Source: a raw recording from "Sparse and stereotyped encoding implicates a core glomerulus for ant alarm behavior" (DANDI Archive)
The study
The authors image odour-evoked calcium responses in the antennal lobe, the brain's first smell centre, of living clonal raider ants (Ooceraea biroi). They ask how alarm pheromones are represented across glomeruli and how alike this is between individuals. Odours were alarm pheromones, general odorants, or paraffin oil as negative control.

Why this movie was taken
One of many odour trials, from the unilateral alarm pheromone set; not chosen for what it shows. A worker aged 92-99 days expresses GCaMP6s in olfactory sensory neurons (ObirOrco-QF2, 15xQUAS-GCaMP6s; also carries ie1-DsRed); their axons end in the glomeruli, and brightness rises with calcium. Right antennal lobe, two-photon; up is lateral, right is anterior (possibly rotated or mirrored). Left panel: fluorescence, dim planes brightened. Right panel: rise over the first two volumes, black 0% or less to white +172%; falls are not shown. Maximum projection of 8 of 33 planes (35-140 µm deep), so depth is lost. 40 volumes, about 1.2 s apart, 0-47.18 s; 0.385 µm per pixel. The alarm pheromone 4-methyl-3-hexanol (48%) was given from 2.3 to 7.3 s. Sideways shifts were corrected, bleaching was not; movement or depth drift can cause speckle, patches or bright edges.

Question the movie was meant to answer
Does fluorescence in the antennal lobe change around the odour, and if so where, when and for how long?

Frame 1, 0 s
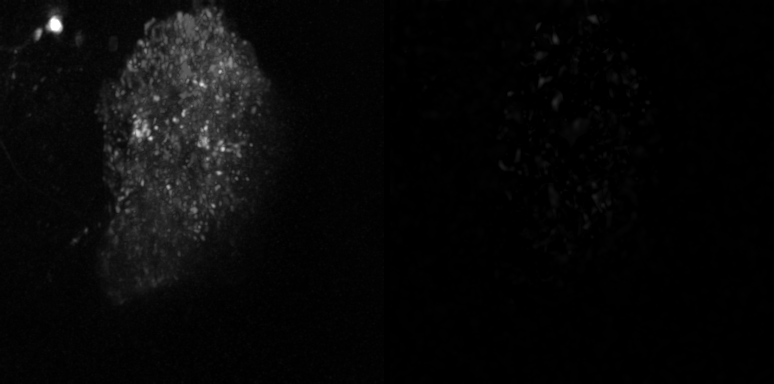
The antennal lobe is at rest here, before any odour arrives. Olfactory sensory neurons in the ant's antenna send their axons into this lobe, and in insects generally, neurons with the same odorant receptor converge on one glomerulus, where they synapse onto projection neurons and local interneurons. Clonal raider ants have about 500 glomeruli, reflecting an expanded receptor family. GCaMP6s is driven by Orco, the co-receptor these receptors need, so the signal reports calcium in the sensory axons and their terminals, the lobe's input rather than its output. When an odorant opens the receptor channels, spikes travel down the axons and calcium enters the terminals, promoting transmitter release. The alarm pheromone 4-methyl-3-hexanol, due at 2.3 s, will test which glomeruli receive that input and for how long.

For now, the axons fill the lobe with modest, uneven fluorescence and many bright puncta, probably varicosities or local GCaMP accumulation; brightness alone does not show that they are active. A bright cell-like body with a thin process lies outside the lobe, its identity uncertain. The rise map holds only faint, scattered specks, with no glomerulus standing out. Because this volume is part of the baseline, that near-darkness is partly built in, and the specks probably reflect noise or slight movement.

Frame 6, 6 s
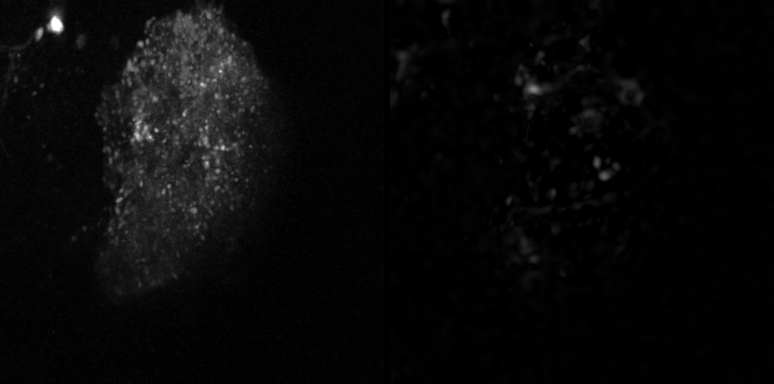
The sensory axons may be starting to respond to the alarm pheromone, but only in a few small places, and the evidence is still weak. By 6 s, 3.7 s into the odour, a posterior-lateral patch with a streak leads: its fluorescence is about a fifth above baseline, after a faint precursor at 3.6 s. A cluster of small spots nearer the centre has gained about a tenth, and a ring-like patch at the anterior-lateral side is only just visible. Most of the lobe stays dark in the rise map, as expected if few receptor types bind 4-methyl-3-hexanol. The ring is a tempting match for a glomerulus, since in most honeybee glomeruli sensory axons end in the outer rind (PMC3807565).

Tissue movement is a serious alternative. Scattered speckle spread over the lobe at 2.4 s, too soon and too broad for a selective response, while the process outside the lobe came into clearer view, suggesting a shift in depth. A rounded patch between the lateral sites has shown in the rise map since 2.4 s, but the fluorescence there has not increased, so it is probably not a response. The others must persist to count.

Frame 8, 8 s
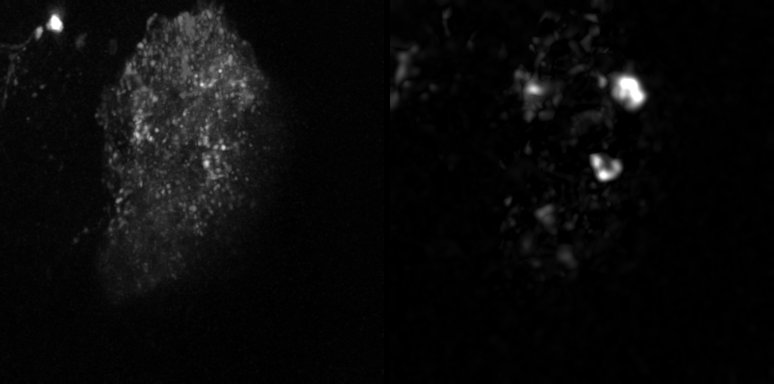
At least two glomeruli are now responding to the alarm pheromone, and the posterior-lateral site is probably a third. The anterior-lateral ring, about 13 µm across, and the central cluster, about 11 µm, brighten in place through three successive volumes, in the raw fluorescence as well. Calcium is therefore probably building up in the terminals of sensory neurons whose receptors detect 4-methyl-3-hexanol. The central spots have joined into an open ring, so they were probably parts of one glomerulus. Its dim core still fits terminals concentrated in a rind, whereas the anterior-lateral site has filled in to become the strongest.

The posterior-lateral site has also grown, to about 35% above baseline. In the same ant this place brightens in a repeat of this odour, and strongly to another alarm pheromone, 6-methyl-5-hepten-2-one, so a glomerulus probably lies there, although movement may distort its outline.

The two strong sites are still rising at 8 s, just after the odour ended at 7.3 s, perhaps because odour lingers at the antenna, spiking continues, or GCaMP6s lags behind calcium. The rounded patch stays weak. A faint, more medial patch is new and unproven.

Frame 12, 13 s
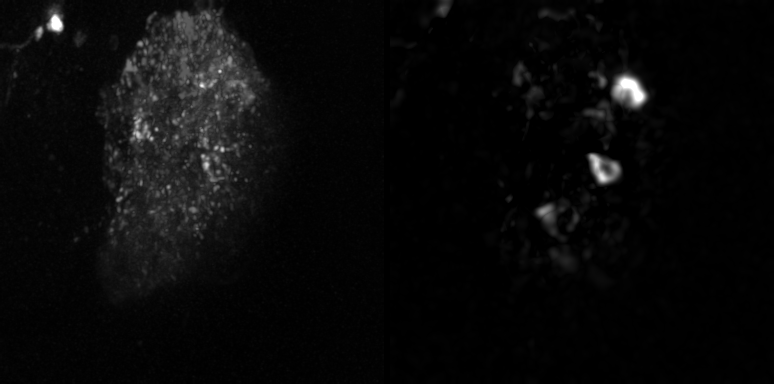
Calcium stays high in both strong glomeruli about 6 s after the odour ended, so their sensory axons are probably still being driven. The central one has closed into a complete rim around a dim core, strengthening the case for terminals in a rind. The anterior-lateral one reaches the top of the scale in parts, but its raw fluorescence has already passed a peak near 11 s. GCaMP6s itself loses its signal at about 1-5 per second at 20 °C (PMC5138832), so sensor lag alone should have let it sag much further; lingering 4-methyl-3-hexanol, given at 48%, prolonged receptor firing or slow calcium clearance fits better.

A medial glomerulus has very probably joined them. The patch that was unproven at 8 s persists in every volume, about 40% above baseline, with a faint arc beside it, and a repeat of this odour in the same ant brightens the same place. Its later rise could mean lower receptor sensitivity.

The posterior-lateral site fades in the rise map at 10 s, recovers at 11 and 12 s and dims at 13 s. Its fluorescence stays some 35-40% above baseline until 12 s, and the dips fall in volumes with less speckle. A real response whose depth keeps shifting is therefore likelier than movement alone.

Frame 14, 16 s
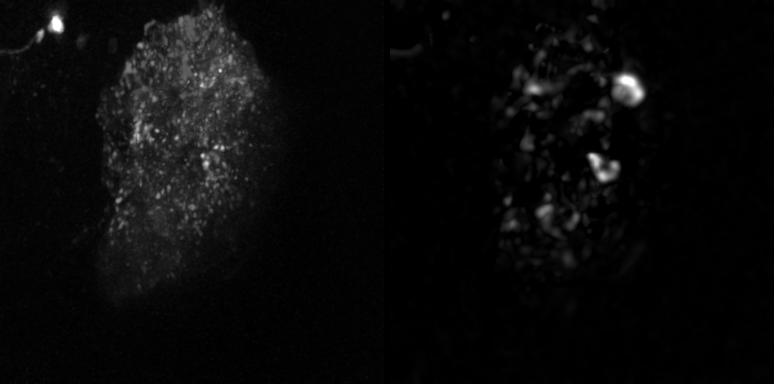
The input to the responding glomeruli is starting to subside a little over 8 s after the odour ended, though most of their calcium signal remains. In the anterior-lateral one, the part at the top of the scale shrinks step by step and the fluorescence falls from nearly 50% above baseline at 11 s to about 30%. The central one dims slightly and its rim opens on the lateral side. Sensory neurons that bind 4-methyl-3-hexanol are perhaps firing less as odour clears or receptors adapt, letting terminals remove calcium.

The tissue probably also moved. From 15 s, speckle spreads across much of the lobe and the process outside the lobe changes. A recruitment of many glomeruli so long after the odour is less likely. The same shift could have altered the central rim.

The posterior-lateral site brightens again with the speckle, but its fluorescence is now only about a quarter above baseline, so it too seems to be subsiding. The medial patch persists with its arc and weakens slightly, still about a third above baseline, as a waning response should.

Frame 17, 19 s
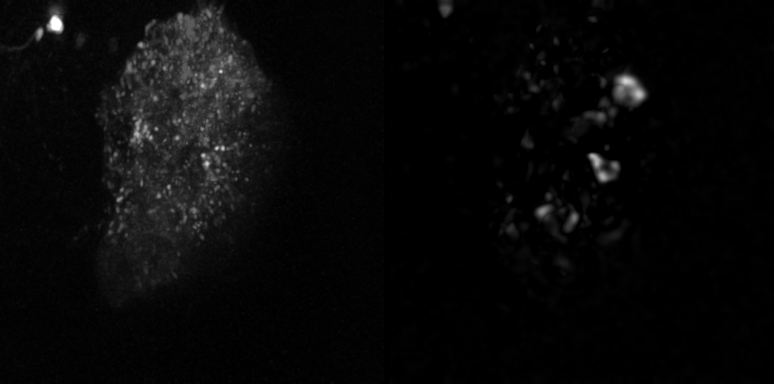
The strong glomeruli are losing calcium slowly, yet both remain clearly active about 12 s after the odour ended. The central one dims from 16 to 19 s while keeping its dim core and lateral gap. The anterior-lateral one fluctuates: it rebounds at 18 s as speckle returns, then loses its brightest part at 19 s, so movement contributes to its time course. Such a slow fall suggests that weak sensory firing is still offsetting calcium removal by terminal pumps and exchangers, perhaps because some 4-methyl-3-hexanol lingers.

By 19 s the speckle has mostly cleared, and the rise along the process outside the lobe has vanished with it, which supports a passing depth shift. The posterior-lateral site has faded too. Its fluorescence has sunk from about 25% to 10% above baseline since 16 s, so a waning response probably contributes as well as the shift.

The medial patch and its arc stay, with fluorescence still about 30% above baseline, which suits a weaker responding glomerulus. A faint patch between the two strong sites also persists, but its changing outline leaves it unproven.

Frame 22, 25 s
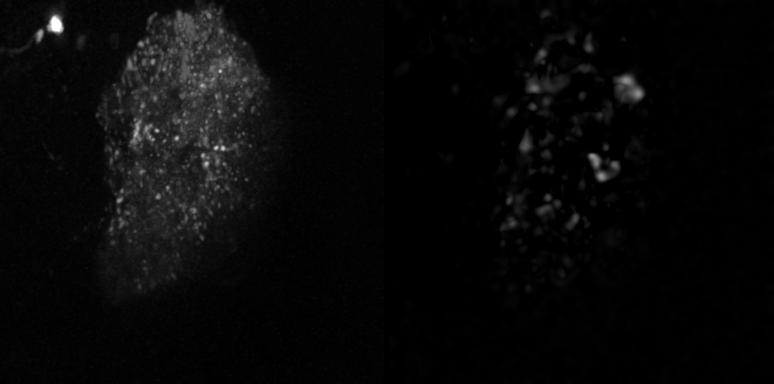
The decline in the anterior-lateral glomerulus is now clear: its calcium signal falls gradually from 21 s and its brightest parts fade, even as speckle increases around it. The central glomerulus dims less, and its rim opens further on the lateral side, leaving a U around the dim core. By 21 s the anterior-lateral fluorescence has fallen to about half of its peak rise, whereas the central one still holds slightly more than half at 25 s. Their sensory neurons are probably firing less as residual 4-methyl-3-hexanol clears or receptors adapt, while terminals gradually remove calcium. Uncorrected bleaching or a depth shift could add to the dimming and reshape the rim.

The medial patch and its arc weaken too, from about 25% above baseline to little more than 15%, and barely exceed the speckle in the rise map. A response ending along with the others is the simplest reading. The faint patch between the strong sites breaks up, giving little support for another.

A wedge-shaped patch on the posterior side, faintly present earlier, jumps in brightness at 22 s, then fades. Its abrupt, late rise, with renewed signal along the process outside the lobe and spreading speckle, suggests movement rather than delayed recruitment.

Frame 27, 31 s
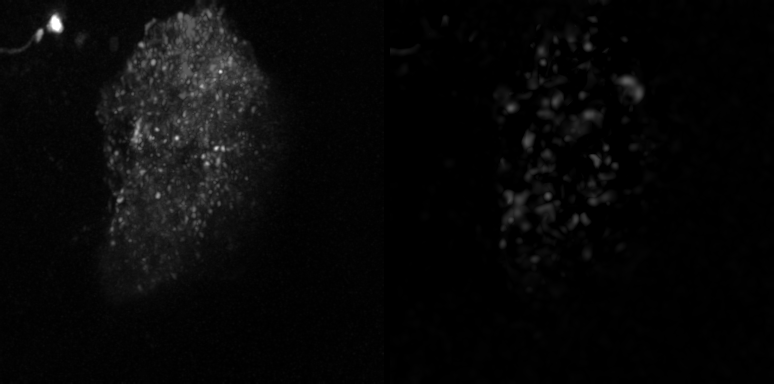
The central glomerulus is now losing its calcium signal fastest. Its U dims and thins from 25 to 28 s while the speckle stays low, so sensory input is probably fading there as terminals remove calcium. It then breaks abruptly into fragments at 29 s, just as a new pattern of speckle spreads over the lobe. A depth shift probably caused that step, so its near-loss by 31 s cannot be read as a full return to baseline.

The anterior-lateral glomerulus dims more gradually in the rise map and keeps its place, remaining the clearest response about 24 s after the odour ended. Its axons may still receive weak drive from residual 4-methyl-3-hexanol, although slow calcium clearance could contribute.

A diffuse patch between the two sites appears at 29 s and is only slightly weaker by 31 s. The speckle around it also keeps much the same pattern, so the lobe has probably moved to a new depth and stayed near it, and the patch is probably a mismatch with the baseline rather than a new response. The medial site is a faint remnant that the shift makes hard to read.

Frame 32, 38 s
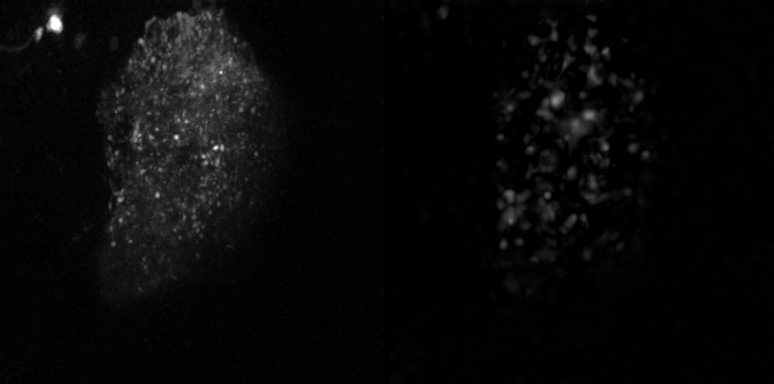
The anterior-lateral glomerulus loses its lead, probably because fading sensory input and a tissue shift now coincide. Its rise spreads outward at 33 s, drops sharply at 34 s, partly returns at 35 s and barely exceeds the speckle by 38 s, about 30 s after the odour ended. Terminals clearing calcium should dim smoothly and within the same outline, so these jumps point to movement. Its axons are probably near baseline, but the moment they got there cannot be read. The central glomerulus shows only fragments that cannot be told from speckle.

The diffuse patch between the two sites brightens at 34 s and holds through 38 s beside a compact spot. An irregular outline around dark gaps at the lateral end of the lobe also appears at 34 s and has mostly broken up by 38 s. The surrounding speckle intensifies at 34 s but keeps much of the pattern it took on at 29 s, as if the lobe had moved further in the same direction. A lasting mismatch with the baseline is therefore likelier than late recruitment of another glomerulus.

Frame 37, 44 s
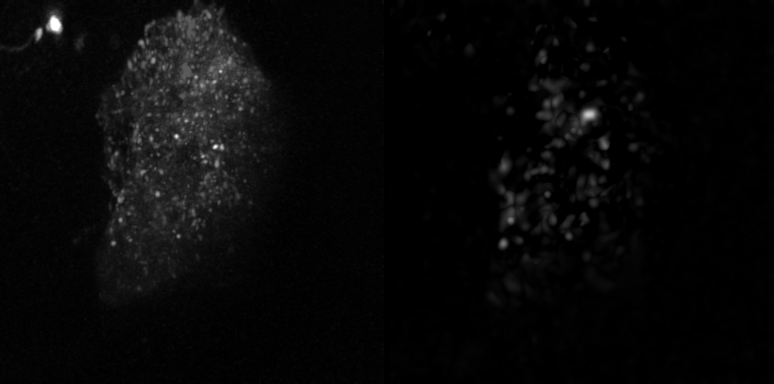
The antennal lobe no longer shows any calcium response that can be tied to the alarm pheromone, about 36 s after the odour ended. Neither strong glomerulus regains its earlier outline, so the sensory axons that detect 4-methyl-3-hexanol are probably close to resting input. A weak residue, or a level below baseline, cannot be excluded.

The tissue is still moving. The diffuse patch weakens at 39 s, recovers by 41 s and breaks into specks at 44 s, while the process outside the lobe shows a rise from 39 to 42 s and then loses it. A streak beyond the lobe's medial edge at 39 s comes and goes, and the irregular outline at the lateral end flares at 40 s and fades by 42 s. Yet much of the speckle keeps the pattern it had at 38 s, so the lobe is probably jittering around a lasting displacement.

The compact spot anterior to the diffuse patch persists, then brightens sharply at 44 s. Spontaneous activity in sensory terminals is possible, but a bright varicosity shifting into the imaged planes is likelier unless the rise lasts.

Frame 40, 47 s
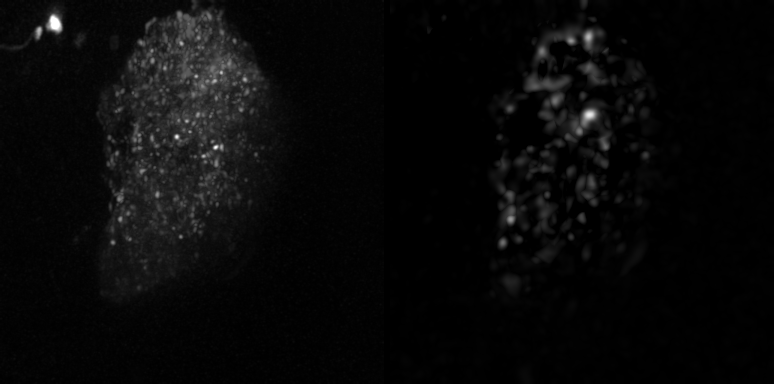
The alarm pheromone glomeruli show no recovery by the end of the recording, about 40 s after the odour, so their sensory axons have probably returned close to resting input. What rises instead is an irregular outline around dark gaps at the lateral end of the lobe. It returns at 45 s, as speckle spreads, and keeps nearly the same shape to 47 s. The same outline came and went around 35 and 40 s, so the tissue is probably revisiting one depth, where structure differs from the baseline. Late or spontaneous firing cannot be excluded, but the odour is unlikely to have recruited this region so late.

The compact spot has stayed bright since 44 s, which makes a passing shift less likely than I suggested. Persistent local calcium or a lasting displacement could both explain it.

Overall, 4-methyl-3-hexanol drove strong input to two glomeruli, very probably a third, medial one, and probably a fourth, posterior-lateral one. It began during the odour, outlasted it by at least 15 s in the strong sites and then faded, with movement hiding the exact end.

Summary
Olfactory sensory neurons carry odour information from the ant's antenna to glomeruli in the antennal lobe. GCaMP6s in their axons reports this input, not the lobe's output. At 0 s the lobe was at rest. Small rises appeared by 6 s, during the odour, and by 8 s two glomeruli, one anterior-lateral (about 13 µm across) and one central (about 11 µm), were clearly gaining calcium. Sensory neurons whose receptors detect 4-methyl-3-hexanol probably drove them, while most of the lobe showed no sustained rise. A posterior-lateral site rose from 6 s and a medial one from 8 s; both were weaker in the rise map, and the first flickered with movement. At 13 s the central glomerulus was a complete rim around a dim core. The strong pair remained active at 19 s while declining, as expected if firing waned and terminals removed calcium. The central outline fragmented at 29 s, when the lobe seems to have shifted in depth; the anterior-lateral one barely exceeded speckle by 38 s. Tissue movement probably caused much of the late patchwork, including an outline at the lateral end that came and went around 35 and 40 s and returned from 45 to 47 s.

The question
Largely answered for place and onset. Fluorescence rises around the odour in two compact glomeruli, very probably in a medial third and probably in a posterior-lateral fourth. A second trial of the same odour in the same ant brightens the same four places with similar timing. The onset falls during the odour, between about 3 and 6 s, with growth to 8-11 s. The rise outlasts the odour's end at 7.3 s by at least 15 s in the strong sites. Its end is unclear, because movement disrupts the central site at 29 s and the anterior-lateral one at 33-35 s. The projection covers only 8 of 33 planes and hides falls, so other responses may be missed. Without an oil control, a response to the air pulse is not formally excluded, but in this ant another alarm pheromone, 6-methyl-5-hepten-2-one, gave no comparable rise in the anterior-lateral, central or medial glomerulus. Sparse responses fit other work, in which a small fraction of about 500 glomeruli responded to alarm pheromones (PMC11265976).

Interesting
1. The central glomerulus keeps a dim core from 8 to 25 s, and shows a similar ring in the repeat trial. Sensory terminals may occupy its rind, as in most honeybee glomeruli (PMC3807565). I am fairly sure of the hollow shape, less of its cause. Single-plane imaging, then staining of sensory axons, synapses and projection neurons, would test this.

2. Calcium stays high long after the odour, and fades at different rates. Corrected for overall dimming, the anterior-lateral glomerulus, the strongest, falls to half its peak rise by about 21 s and the central one by about 25 s, in both trials. Lingering odour, prolonged receptor firing or slow calcium clearance could explain the persistence; different receptor sensitivity or adaptation could explain the order. I am fairly sure of the persistence, less of the order, given movement. Measuring odour at the antenna with a photoionisation detector, recording from sensilla and lowering the dose would separate these.

3. The posterior-lateral site may be shared between odours. In the same ant 6-methyl-5-hepten-2-one drives this place strongly and is clear by 5 s, whereas 4-methyl-3-hexanol drives it more weakly, from 6 s. A broadly tuned receptor could explain this, or neighbouring glomeruli overlapping in the projection. I have moderate confidence. Both odours at matched concentrations, imaged plane by plane with depth correction, would test it.

